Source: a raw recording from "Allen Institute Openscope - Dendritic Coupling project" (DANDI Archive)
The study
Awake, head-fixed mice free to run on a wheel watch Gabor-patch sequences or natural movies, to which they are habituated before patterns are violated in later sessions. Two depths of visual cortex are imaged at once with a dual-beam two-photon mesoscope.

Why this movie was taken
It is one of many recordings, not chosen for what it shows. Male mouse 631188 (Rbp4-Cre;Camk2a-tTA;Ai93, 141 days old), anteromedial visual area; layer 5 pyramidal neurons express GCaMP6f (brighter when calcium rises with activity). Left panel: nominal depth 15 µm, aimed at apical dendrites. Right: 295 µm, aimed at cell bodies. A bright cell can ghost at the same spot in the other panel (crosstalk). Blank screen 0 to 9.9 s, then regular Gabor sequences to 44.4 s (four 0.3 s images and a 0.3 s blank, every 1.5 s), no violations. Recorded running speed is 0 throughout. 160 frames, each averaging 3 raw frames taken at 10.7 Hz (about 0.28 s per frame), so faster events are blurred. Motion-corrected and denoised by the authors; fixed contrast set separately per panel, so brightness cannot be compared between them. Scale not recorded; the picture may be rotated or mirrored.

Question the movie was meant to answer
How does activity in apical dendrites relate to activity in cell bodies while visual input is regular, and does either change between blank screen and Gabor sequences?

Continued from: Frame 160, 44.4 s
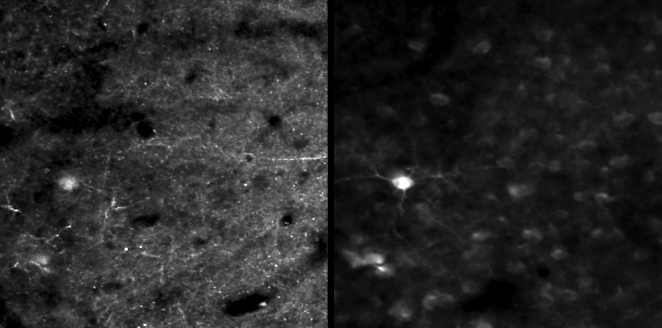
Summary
Layer 5 pyramidal neurons spike from their cell bodies, while their apical tufts receive long-range input in layer 1. From other work, back-propagating spikes and dendritic calcium spikes can couple the two compartments. GCaMP6f showed mostly sparse, staggered somatic bursts here, with brief shared episodes. During the blank, several cells overlapped at 5.3 s, and the persistently bright neuron burst at 3.4 s and again at 6.7 to 7.3 s, each time with the same layer 1 branches. After Gabor onset, the star cell and several others burst together (10.6 to 11.4 s). Later sequences mostly brought single-cell turns, broken by group bursts with layer 1 flares at about 19.3 s and 31.3 to 31.6 s, and by a quieter stretch from 32.1 to 36.6 s. The star cell burst again at 42.4 and 44.4 s. Calcium repeatedly left thin dendrites before somata, as expected of faster clearance in fine processes. Rounded superficial blobs that followed active somata were probably crosstalk.

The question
The movie answers this partly. Layer 1 flares and somatic rises tended to occur in the same frames (correlation about 0.6, against at most about 0.15 in 95% of time-shifted comparisons), and the deep plane hardly changed beneath the branches, so crosstalk does not explain them. Several branches followed one soma more closely than chance alignment would predict. The coupling was not one-to-one: strong somatic bursts passed without a branch flare (12.0, 27.9 to 29.0 s). This fits V1, where tuft events nearly always appear in the soma but about 40% of somatic events fade before the distal tuft, and visual stimulation does not alter the coupling (PMC6974354). Branches sometimes rose up to one frame early (29.6, 38.5, 44.1 s), but frame averaging, slower somatic kinetics and untraced parents leave direction open. Both compartments were active during blank and Gabors. Somatic rises were somewhat more frequent during Gabors (about 0.11 against 0.06 per cell per second), mostly because of the first 20 s, and the burst at 10.6 to 11.4 s suggests an onset effect. However, rises did not favour any image or the short blank, and three other recordings with this protocol showed no onset burst of that size. One short blank, always first, cannot establish or exclude a change.

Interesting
First, a cluster of layer 1 segments beside the vessel flared only at 10.9 to 11.2 s and 31.3 to 31.8 s, the two strong bursts of the angular cell. It is probably that cell's tuft, with moderate to high confidence. The vertical segment rose similarly with the star cell (10.9, 42.4 and, in part, 44.1 s), and the straight and oblique branches with the persistently bright cell (3.4, 7.0, 15.9, 38.5 s). Sparse labelling with a traced apical trunk and faster imaging would test parentage and order.

Second, the left member of the close pair rose with the angular cell at 11.2, 14.8 and 31.6 s, and with the lower-field soma at 14.8, 19.5 and 31.6 s, more often than time-shifted data would predict. The angular cell was silent at 19.5 s. A loose recurring ensemble is possible, with moderate confidence; the full session, with pupil tracking for arousal, would test it.

Third, two lobes flank the persistently bright soma: the upper one flared repeatedly (16.8, 22.1, 27.4, 29.6, 33.2, 43.0 s) and the lower one at 13.7, 20.1 and 43.0 s, mostly without that soma rising. Separate, overlapping neurons are fairly likely; a z-stack and demixed, unsaturated traces would decide, and would show which cell owns the forked layer 1 processes.

